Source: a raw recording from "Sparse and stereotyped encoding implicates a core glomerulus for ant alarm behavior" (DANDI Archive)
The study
The authors image odour-evoked calcium signals in the antennal lobe, the brain's first smell centre, of living transgenic clonal raider ants (Ooceraea biroi). They ask how alarm pheromones are represented across its glomeruli, and how alike this is between individuals. The collection covers alarm pheromones, general odorants and a paraffin oil control in many ants.

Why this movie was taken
It is one trial from the unilateral alarm pheromone set, in a worker 97-104 days into adulthood. The alarm pheromone 4-methyl-3-heptanone (3%) is given from 2.3 to 7.3 s. GCaMP6s in olfactory sensory neurons (ObirOrco-QF2, 15xQUAS-GCaMP6s) brightens as calcium rises in their axons. Right antennal lobe; up is lateral, right is anterior, though the picture may be rotated or mirrored. Left panel: fluorescence, dim planes brightened. Right panel: rise over the first two volumes, black 0% or less to white +150%; falls are not shown. Each frame is a maximum projection of 8 of 33 planes (35-140 µm deep, 15 µm apart), so depth is lost. 40 frames, about 1.2 s apart, 0-47.18 s; 0.385 µm per pixel. Sideways shifts are corrected, but movement or depth drift can cause speckle, patches or bright edges on the right. Bleaching is not corrected.

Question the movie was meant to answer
Does fluorescence change in the antennal lobe around the odour pulse, and if so where, when and for how long?

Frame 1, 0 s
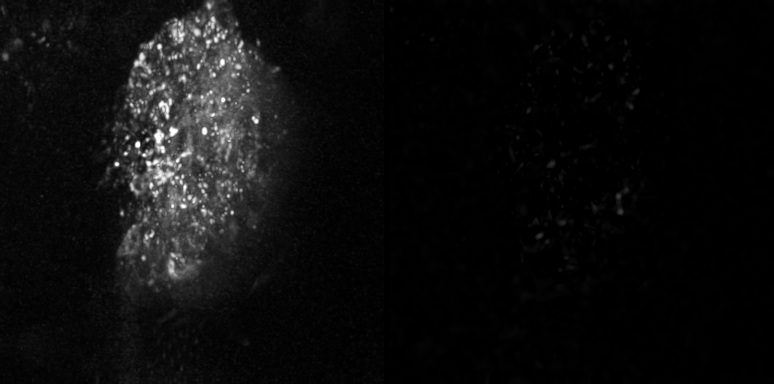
The right antennal lobe is at rest, filled with the axon endings of olfactory sensory neurons whose cell bodies sit out in the antenna. In insects generally, each of these neurons makes one main odorant receptor plus the co-receptor Orco, and axons sharing a receptor converge on the same glomerulus, so an odour's identity becomes a pattern of active glomeruli. Clonal raider ants have roughly 500, far more than a fruit fly. There the axons release transmitter onto projection neurons and local interneurons, which carry no sensor here.

When odour opens Orco channels, spikes travel to the terminals and calcium enters; GCaMP6s reports that presynaptic step. The pulse of 4-methyl-3-heptanone will test whether a few glomeruli or many take up the alarm signal.

Resting GCaMP6s already outlines the lobe as a dense, granular neuropil, with curved outlines near its medial end that may be glomerular borders. The many bright grains are probably axon swellings or sensor accumulations, so brightness here does not mean activity. The rise map holds only faint, scattered flecks with no glomerulus-sized patch, as expected from noise and slight movement, because this volume is itself part of the baseline and no odour has arrived.

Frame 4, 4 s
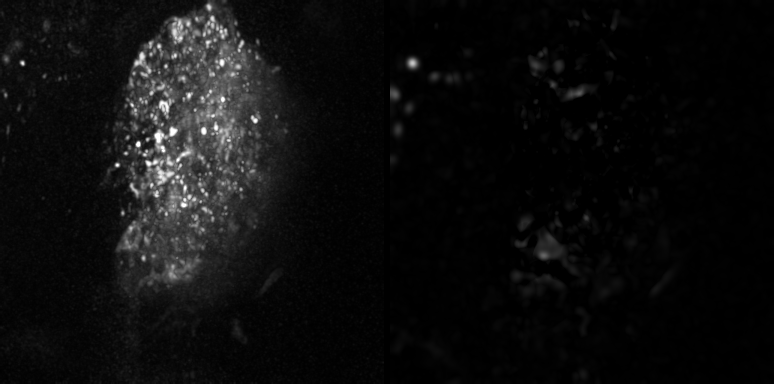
Beaded, axon-like fibres beyond the posterior-lateral side of the lobe are the first to respond to 4-methyl-3-heptanone. They are barely visible before the odour, and in the volume that starts about 1.3 s into the pulse their swellings brighten severalfold, as one row running toward the lobe and a second along its posterior side. Displaced tissue is an unlikely cause, because a bright spot beside them hardly changes and a second trial of this ketone in the same ant lights the same fibres in the same volume. They may be sensory axons running outside the glomeruli, or other neurons in which the Orco driver is active; the view cannot tell.

Near the medial end, a compact rise came one volume earlier, when the pulse had barely begun, and it is already weaker. The curved outlines there have lost their form, and streaks beyond the lobe appeared before the odour, so brain movement explains that rise better. A fainter elongated rise in the lateral lobe is seen in only one volume. Most of the neuropil stays flat, so any response so far is sparse.

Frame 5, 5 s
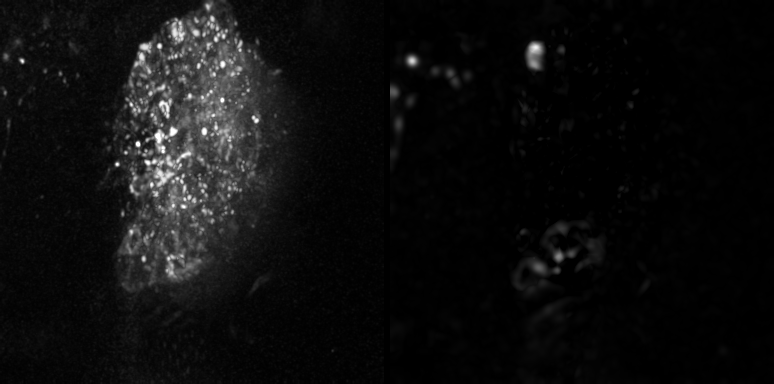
Sensory neuron axons in one small region at the posterior-lateral edge of the lobe are now probably responding strongly to 4-methyl-3-heptanone, which is still flowing. Calcium-reported fluorescence there has roughly doubled in a compact, sharp-edged patch about the size of a glomerulus, where only a faint, ragged rise showed one volume earlier. Axons sharing a receptor fire together, so a whole glomerulus should light as one unit, as this patch does. Most of the surrounding neuropil stays flat, which argues for a sparse response rather than a lobe-wide one.

The beaded fibres outside the lobe keep their rise and more of their length now shows, as expected of a response that continues while odour flows. The medial rise still looks like movement: it has broken into rings and arcs as curved outlines reappear in the tissue. The elongated lateral rise has vanished. Because the brain is still moving, the new patch needs to last through several volumes before it counts as secure.

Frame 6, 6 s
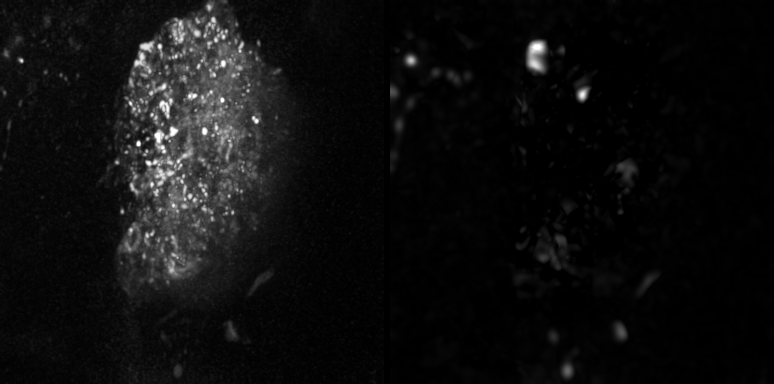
The sensory neuron axons at the posterior-lateral edge of the lobe are still responding while 4-methyl-3-heptanone flows. Their calcium-reported rise has held its place and outline for a second volume and grown stronger, which makes a glomerular response more likely. That continued climb fits ongoing spiking with calcium building up in the terminals, plus the slow kinetics of GCaMP6s.

A second, smaller spot has now appeared further anterior within the lateral lobe. It could be another receptor's axons recruited later, perhaps because they are less sensitive to this ketone, but it is smaller than the first patch and could be a bright grain shifted into view. A fainter, ragged rise at the anterior edge is less convincing still.

The brain keeps moving: the medial rings have broken up into fragments, supporting the movement reading, and new structures have come into view beyond the medial end, outside the neuropil. The rest of the lobe stays mostly flat, so the response remains sparse.

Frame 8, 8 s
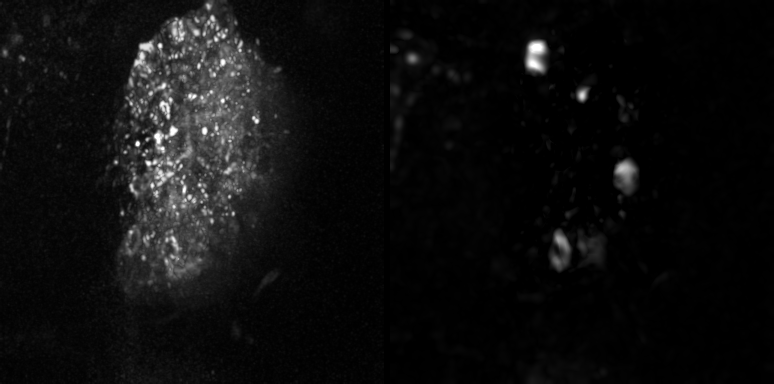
The sensory neuron axons in the posterior-lateral glomerulus keep their calcium high about a second after 4-methyl-3-heptanone stopped. Their patch has now held its place for four volumes while displaced structures beyond the medial end came and went, so movement is a poor explanation. The persistence may combine lingering odour or spiking with slow calcium clearance and slow GCaMP6s decay, and cannot yet separate them. The beaded fibres outside the lobe behave differently: they held their rise through most of the pulse and are already fading, so their drive seems to follow the odour more closely.

A second group of axons, at the anterior edge, has probably joined. I called this rise unconvincing, but it has strengthened over two volumes into a compact, rounded patch resembling a glomerulus. Its later climb could reflect lower receptor sensitivity or slower odour build-up at those neurons. The small lateral spot persists without growing, and a faint, mottled rise has appeared between the anterior patch and the lateral tip.

Near the medial end, an oval glomerulus has brightened along its rim. Its outline was faintly visible earlier in nearly the same place, so calcium in its axons probably contributes, although tissue movement distorts the rise. Most of the lobe is still flat.

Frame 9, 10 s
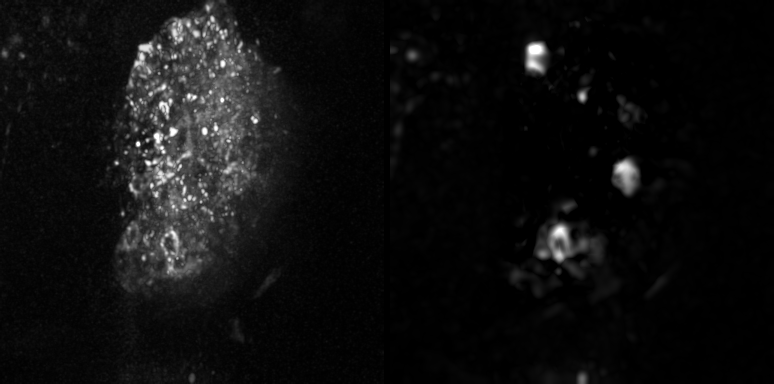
The sensory neuron axons in the two candidate glomeruli, posterior-lateral and anterior, still hold high calcium more than 2 s after 4-methyl-3-heptanone stopped. The posterior-lateral patch keeps its place with little overall decay. The anterior patch is stronger again by nearly half and just as compact, which makes a true response there more likely. Slow calcium clearance and GCaMP6s decay could sustain both signals, but a rise this late suggests that some odour or spiking probably outlasts the pulse. The beaded fibres outside the lobe have lost more than half of their rise and the small lateral spot has begun to dim, so activity is not ending everywhere at the same rate.

At the medial end, the rim of the oval glomerulus is brighter than at any time so far, at a site where it was only faint before the odour. A late rise of calcium in its axons fits this. Movement adds to the picture: the weak, irregular rises around the oval follow no glomerular outline, and a spot has appeared far outside the lobe. The faint mottled patch strengthens slightly, and most of the remaining neuropil stays flat.

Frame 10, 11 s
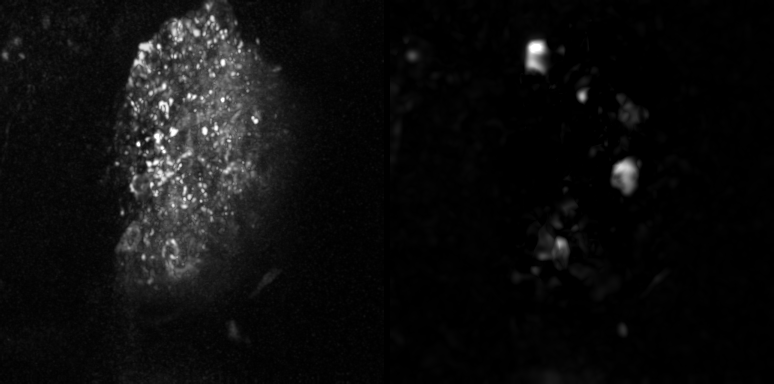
The sensory neuron axons in the posterior-lateral and anterior glomeruli still hold calcium high nearly 4 s after 4-methyl-3-heptanone stopped. Both patches keep their place and outline, with no decay in the posterior-lateral one and only a slight drop in the anterior one. These terminals are probably still being driven by residual odour or continued spiking, with slow calcium clearance prolonging the signal. The beaded fibres outside the lobe have by now lost about two-thirds of their rise, so the sensor's own decay is unlikely to explain the persistence in the glomeruli.

The medial oval behaves differently. Within one volume its rise has dropped sharply and changed from a ring to a dimmer, partly filled oval, and most of the irregular rises around it have faded. Its outline in the resting tissue shifted by a few micrometres at the same time, and the spot outside the lobe gave way to another elsewhere. Movement or a depth shift therefore explains this sudden drop better than calcium decay, and a response underneath remains likely.

Between the anterior glomerulus and the lateral tip, a faint, mottled rise has held its place for three volumes. It could be a weakly driven third glomerulus, but it is barely above the background.

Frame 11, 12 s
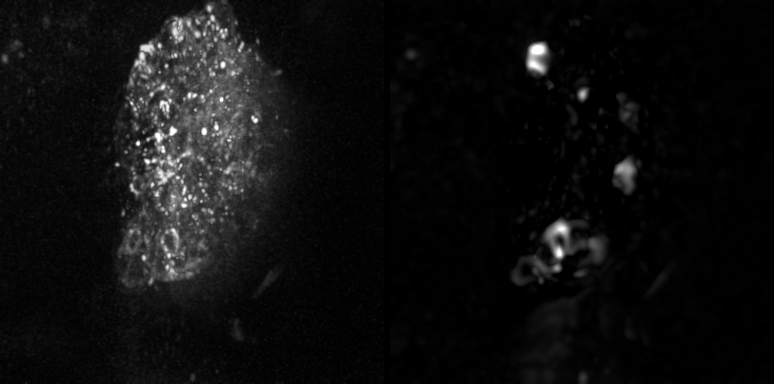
The sensory neuron axons in the anterior glomerulus may be starting to clear their calcium, nearly 5 s after 4-methyl-3-heptanone stopped. Their patch keeps its place and outline but is somewhat dimmer, as expected if spiking wanes and terminals pump calcium out faster than it enters. One volume during movement cannot establish decay. The posterior-lateral axons show no such drop, so the two receptor groups may differ in sensitivity or in how long they keep firing. The faint, mottled rise near the lateral tip holds its place and strength, which modestly supports a weakly driven glomerulus there.

At the medial end, the oval glomerulus has come back with a clear, bright rim as its outline returned to its earlier position. Several other arcs brightened with it within one volume, and a diffuse rise appeared beyond the lobe, where no response is expected. Axons in a sustained response should not dim and rebound in step with displaced borders, so movement sets these swings. The oval's rim is nevertheless much brighter than it was before the odour, which fits lasting calcium in its axons.

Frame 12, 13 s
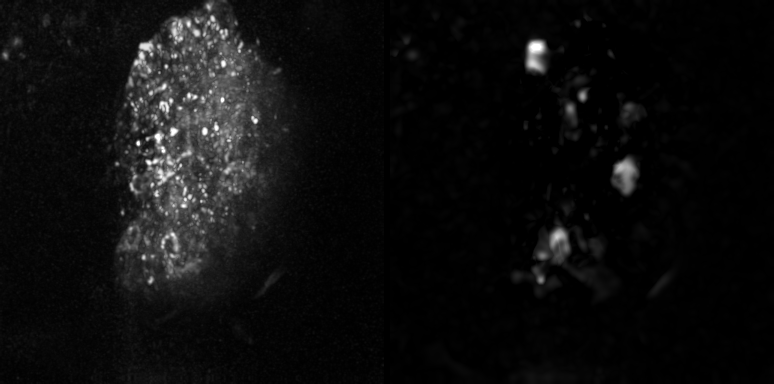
The sensory neuron axons in the anterior glomerulus have regained part of their signal, nearly 6 s after 4-methyl-3-heptanone stopped. Their patch is fuller than a volume earlier but still about a fifth below its 10 s peak. Clearing may therefore have begun, with movement exaggerating the dip at 12 s. The posterior-lateral axons also stay high, so both receptor groups are probably still being driven, by lingering odour or continued firing, with slow clearance adding to it. The beaded fibres outside the lobe have nearly lost their rise.

The medial arcs have collapsed again within one volume, and the rise beyond the lobe has largely vanished, so those follow movement. The oval glomerulus shows a weaker, partly filled rise but keeps a bright rim in the resting tissue. It has now stayed bright through two such cycles, as calcium in its axons would.

A short, elongated rise has strengthened beside the small lateral spot, but with one volume of support it could be displaced axons. The faint mottled rise near the lateral tip persists, so a weakly driven third glomerulus remains possible.

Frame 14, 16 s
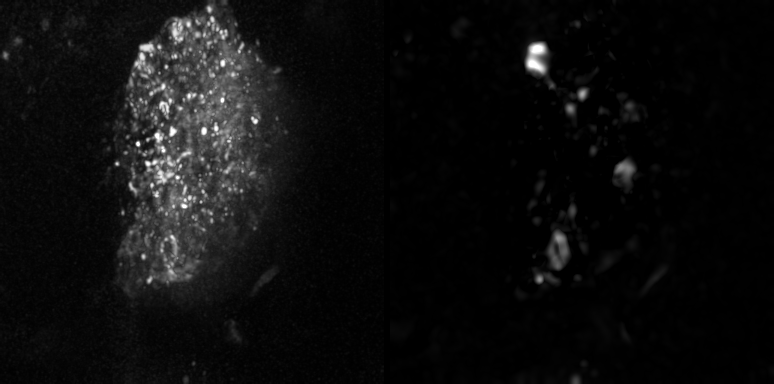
The sensory neuron axons in the anterior glomerulus are now probably clearing calcium, about 8 s after 4-methyl-3-heptanone stopped. Their patch has dimmed over two successive volumes to less than half its peak while keeping its place, as expected if firing wanes and calcium extrusion overtakes entry. The dip and partial recovery at 12-13 s fit the start of the same decline, though a depth shift could contribute. The beaded fibres outside the lobe are back to baseline.

The posterior-lateral axons do not follow: their signal is at least as strong as before, with a dim band between two bright parts. Such a difference argues against simple odour washout or GCaMP6s kinetics setting both time courses. These receptor neurons may be more sensitive to residual odour or may fire longer, but displacement of bright axons could also be adding to the signal.

The elongated lateral rise has shortened to a spot, and the mottled candidate third glomerulus stays faint but in place. Medially, the oval glomerulus keeps its bright rim while its diffuse surroundings faded. Lasting calcium there is likely, although its strength swings with movement. Spots came and went beyond the lobe.

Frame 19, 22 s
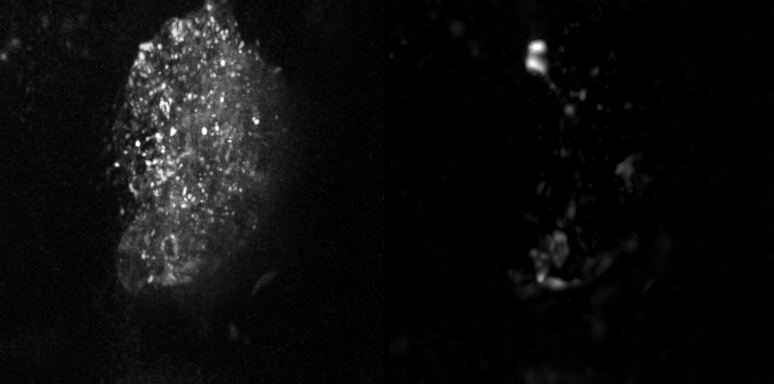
The sensory neuron axons in the anterior glomerulus keep clearing calcium, now about 15 s after 4-methyl-3-heptanone stopped. Their patch dims gradually to about a fifth of its peak and loses its compact outline while staying in place. This slow fall supports the decay noted at 16 s and fits waning drive with calcium extrusion overtaking entry, although its fraying edge suggests some displacement too. The mottled candidate third glomerulus has almost disappeared after roughly 10 s, so any response there was weak and transient. The small lateral spot has faded steadily in place to about a quarter of its peak.

The posterior-lateral axons still hold a strong rise, but it has begun a slow decline that is most uneven in the medial part; only the lateral part still reaches the display ceiling. The dim band between the parts is now clearer; they could be two neighbouring glomeruli or one partly displaced. Such long persistence fits prolonged firing with slow clearance, with movement adding to the unevenness.

Medially, the rim of the oval glomerulus has waxed and waned between volumes and is weaker overall than at 12 s. A new arc follows the lobe's border as that edge sharpens in the resting tissue, which movement explains best.

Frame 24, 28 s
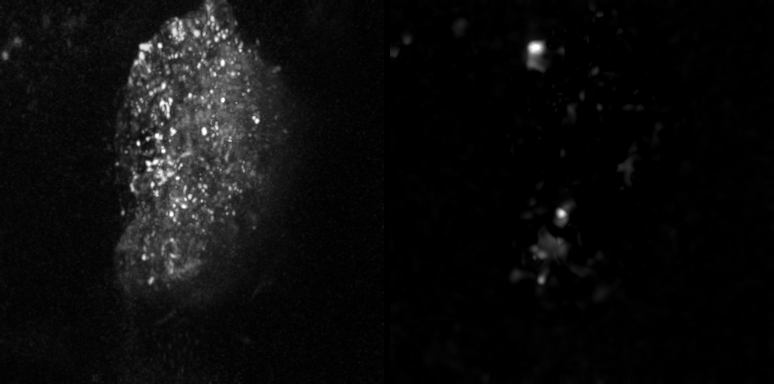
The sensory neuron axons in the anterior glomerulus have nearly finished clearing calcium, about 21 s after 4-methyl-3-heptanone stopped. Their patch has thinned to a faint, ragged remnant that flickers as the brain moves but regains neither its strength nor its rounded outline, which fits receptor drive having largely ended.

The posterior-lateral patch now behaves as two parts. Its lateral part still reaches the display ceiling at its centre and falls only slowly, but its medial part dims, rebounds and dims again within a few volumes. The rebound coincides with return of the medial ring, so displacement probably contributes to that half. In the lateral part, a slow fall in a fixed place fits lasting calcium, but a persistent shift is not excluded.

Medially, the border arc vanished within one volume, and a bright spot lateral to the ring came, faded and returned. Axons are unlikely to switch calcium on and off this way, so brain movement remains the better explanation for those. The ring itself, the rim of the oval glomerulus, has dimmed well below its 10 s level, as expected if its axons are clearing calcium too.

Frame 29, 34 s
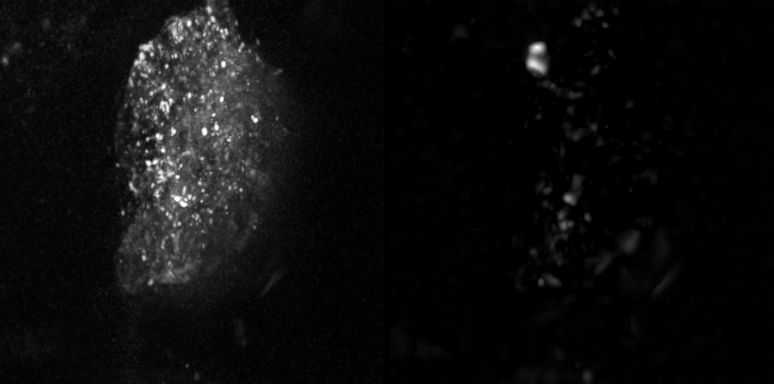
The sensory neuron axons in the anterior glomerulus have essentially finished clearing calcium, about 27 s after 4-methyl-3-heptanone stopped. Their ragged remnant faded to the level of the surrounding flecks and has not recovered, so receptor drive there has probably ended and extrusion has returned the terminals close to rest.

The posterior-lateral axons still show a strong rise. The lateral part stayed near the display ceiling, then dimmed slightly in the last volume just as the medial part, weak until then, brightened abruptly. This rebound came without the medial ring, contrary to the link I drew at 28 s, but alongside fresh signs of movement, so displaced bright axons remain likelier than renewed firing. Lasting calcium in the lateral part is possible but unproven.

Medially, the bright spot vanished, returned for three volumes and vanished again, while a streak and diffuse rises appeared beyond the lobe's anterior-medial border. The brain is probably moving between recurring positions, not recruiting new receptor groups.

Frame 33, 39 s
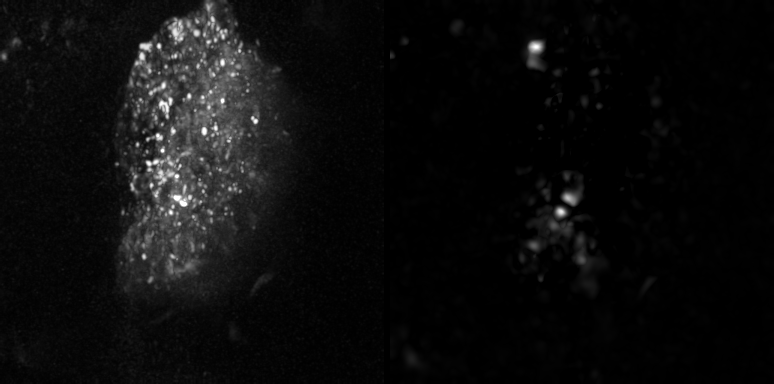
The sensory neuron axons show no new odour response about 32 s after 4-methyl-3-heptanone stopped, and those in the anterior glomerulus remain near rest. Receptor drive there therefore seems to have ended without a late second phase.

In the posterior-lateral patch, the medial part lost its sudden rebound within one volume, partly returned and dimmed again, supporting displacement over renewed firing. The lateral part stays in place but has declined slowly to roughly two-thirds of its peak, more than the rest of the lobe has faded. Lingering calcium that is gradually cleared fits this better than a fixed shift of bright axons from their baseline position, although a shift is not excluded.

Medially, a compact spot flared, was lost for two volumes, then returned as the rise beside it broadened again. Both times a faint streak appeared beyond the lobe's medial end and the resting outlines blurred. GCaMP6s usually clears a strong signal more slowly than that, so the brain is probably alternating between two positions.

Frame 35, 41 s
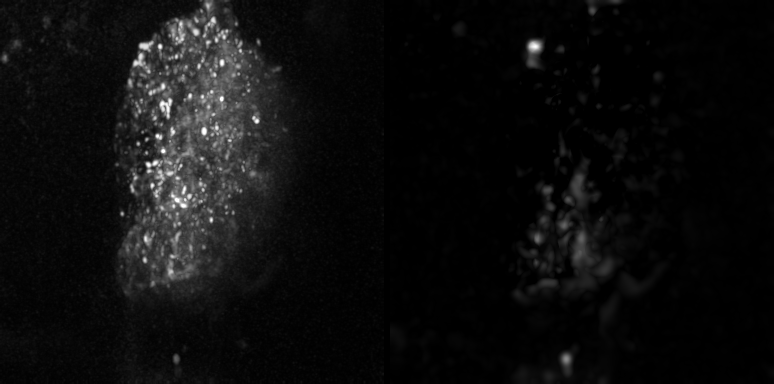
The sensory neuron axons show no new odour response about 33 s after 4-methyl-3-heptanone stopped; instead, the medial brain has moved again, this time more strongly. The compact medial spot disappeared first and the rise beside it shrank. One volume later, both had given way to dim, elongated rises through the medial lobe and along its border. In the same volume, oval outlines reappeared in the resting neuropil and a bright spot came into view well beyond the lobe, where no antennal lobe glomerulus lies. Terminals driven by one receptor should brighten within their own glomerulus, not along a border and outside it.

This arrangement matches neither recent state, so the two alternating positions I proposed at 39 s are too simple.

The posterior-lateral patch hardly changed. That region probably moves less, so this jolt does not explain its signal, but lingering calcium and a lasting shift both remain possible. The anterior glomerulus shows only faint flecks, consistent with terminals near rest.

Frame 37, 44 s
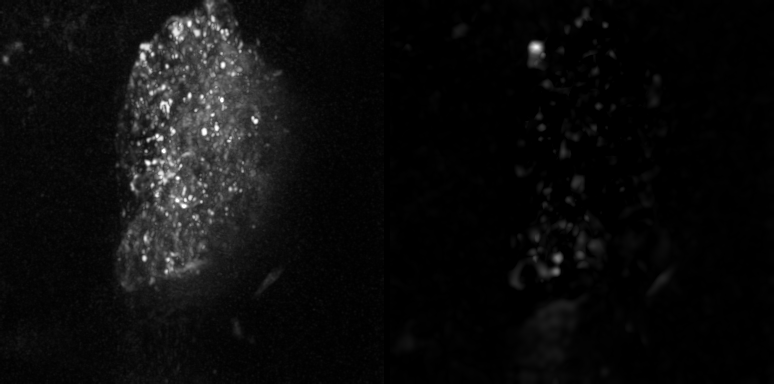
The sensory neuron axons show no new odour response about 37 s after 4-methyl-3-heptanone stopped, while the medial brain passes through two more arrangements. The elongated rises first gave way to a compact crescent near the lobe's anterior-medial side, about the size of a glomerulus. One volume later it had broken into fragments, and a hooked rise with two small spots appeared further posterior. GCaMP6s in one set of terminals would not normally lose a strong signal so fast while its neighbours gain one. Meanwhile the spot beyond the lobe vanished, a spindle-shaped structure outside its anterior-medial border sharpened in the resting tissue, and a diffuse rise formed past the medial end. Movement, probably including depth shifts, explains these changes best.

The posterior-lateral axons keep their strong lateral signal in place, while the medial part stays weak. Its steadiness through this upheaval argues against moment-to-moment jitter, but not against a lasting shift. The anterior glomerulus still shows only faint flecks, so its terminals probably remain near rest.

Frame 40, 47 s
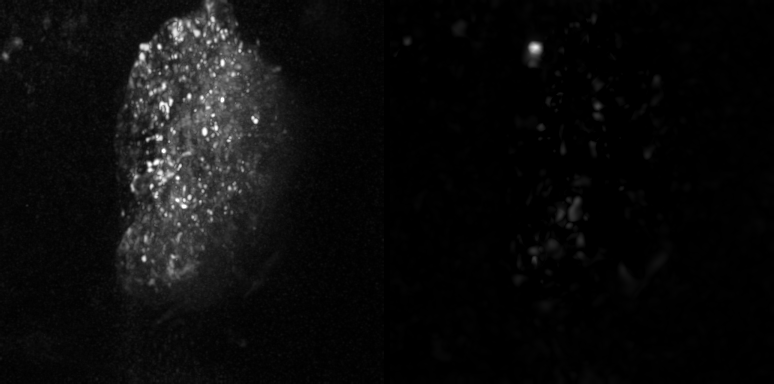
The sensory neuron axons end the recording with no new odour response, about 40 s after 4-methyl-3-heptanone stopped. Those in the anterior glomerulus show only faint flecks, so their transient rise and slow return remain a clear case of a true calcium response within the lobe.

The posterior-lateral axons still show a rise in their lateral part, now about half its peak. The medial part brightened for one volume, a flicker better explained by displacement than by a burst of firing, and then fell back close to rest. The lateral part has declined more than the rest of the lobe has faded, so lingering calcium is more likely than a fixed shift of bright axons. Without a full return to baseline, a contribution from such a shift cannot be excluded.

Medially, the hooked rise and its two spots vanished within one volume, and scattered grains then brightened further lateral. Beyond the lobe, the spindle-shaped structure faded into a dim V-shaped rise. Brain movement again explains both best. The bright rim of the medial oval is gone, and the beaded fibres outside the lobe have stayed dark since about 15 s. Across the trial, most receptor groups showed no convincing response, so any alarm signal here was probably carried by few glomeruli, as reported for younger workers of this ant (PMC11265976).

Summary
Olfactory sensory neurons carry odour information from the antenna to glomeruli, where axons that probably share a receptor release transmitter. GCaMP6s reports calcium in those axons. At rest (0 s) the rise map held only flecks. During 4-methyl-3-heptanone (2.3-7.3 s), beaded, axon-like fibres beyond the posterior-lateral side of the lobe lit first, by 4 s, faded as the pulse ended and were dark by about 15 s. Axons in a compact posterior-lateral patch brightened strongly by 5 s. An anterior, glomerulus-sized group rose from 6 s, peaked near 10 s, fell below half by about 15 s and was near rest by 28 s. An oval glomerulus near the medial end brightened along its rim from about 7-8 s, was strongest at 10-12 s and faded over the next 20 s. These rises and falls fit receptor-driven calcium entry followed by waning drive and extrusion.

The posterior-lateral patch declined slowly: its lateral part was still at about half its peak at 47 s, while its medial part flickered and fell close to rest. A faint mottled patch rose at about 8-18 s, and a small lateral spot rose at 6 s and faded by 28 s. Other medial arcs and spots changed with displaced tissue borders and mostly report brain movement, which also made the oval's signal swing from volume to volume. Most of the neuropil stayed flat.

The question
Largely answered. Fluorescence rose around the pulse in a few compact places. In a second trial of the same ketone in this ant, the outside fibres and the posterior-lateral patch lit in the same volumes, and the anterior, oval and mottled sites rose within a few seconds of the times seen here. That argues for odour-locked responses rather than chance movement. The posterior-lateral site also started each trial dim, so no permanent shift explains its brightness. Responses ended at different times: the outside fibres halved in about 2.5 s, the anterior glomerulus in about 4-5 s, and the lateral part of the posterior-lateral patch only by the end of the recording, partly because of bleaching. The small lateral spot did not recur at the same time in the second trial and stays uncertain. No paraffin oil trial was compared, so odour specificity is not proven, and responses in undisplayed planes or decreases would be missed.

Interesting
1. The first cells to respond lie outside the lobe. The beaded fibres lit about 1.2 s before any convincing glomerular response, appeared again in the second trial and, more weakly, at a similar site in one of two other ants given this ketone, and stayed dark in this ant's 4-methyl-3-heptanol trial. I am fairly sure of the response and unsure what they are: sensory axons outside the glomeruli, or other neurons in which the driver is active. Tracing them to their cell bodies in fixed brains would tell.

2. The receptor groups switch off at different rates. Fibres that clear within seconds show that the sensor alone does not set the slow decay elsewhere, so the posterior-lateral axons may be more sensitive to residual odour, fire longer or clear calcium slowly. I am moderately sure of the difference and unsure of the cause. Several concentrations, an odour-concentration monitor and a calcium-independent reference label would test it. The two parts of that patch also diverge after about 24 s, so they may be two neighbouring glomeruli; the unprojected planes could show a boundary.

3. The medial oval brightens as a ring with a dim centre, and the same outline is faintly present at rest. Its sensory axons may therefore be concentrated in the glomerular rim. I am moderately sure that the oval responds and less sure of the rim, since projection could produce rings. High-resolution imaging of fixed lobes, labelling sensory axons and synapses, would test it.

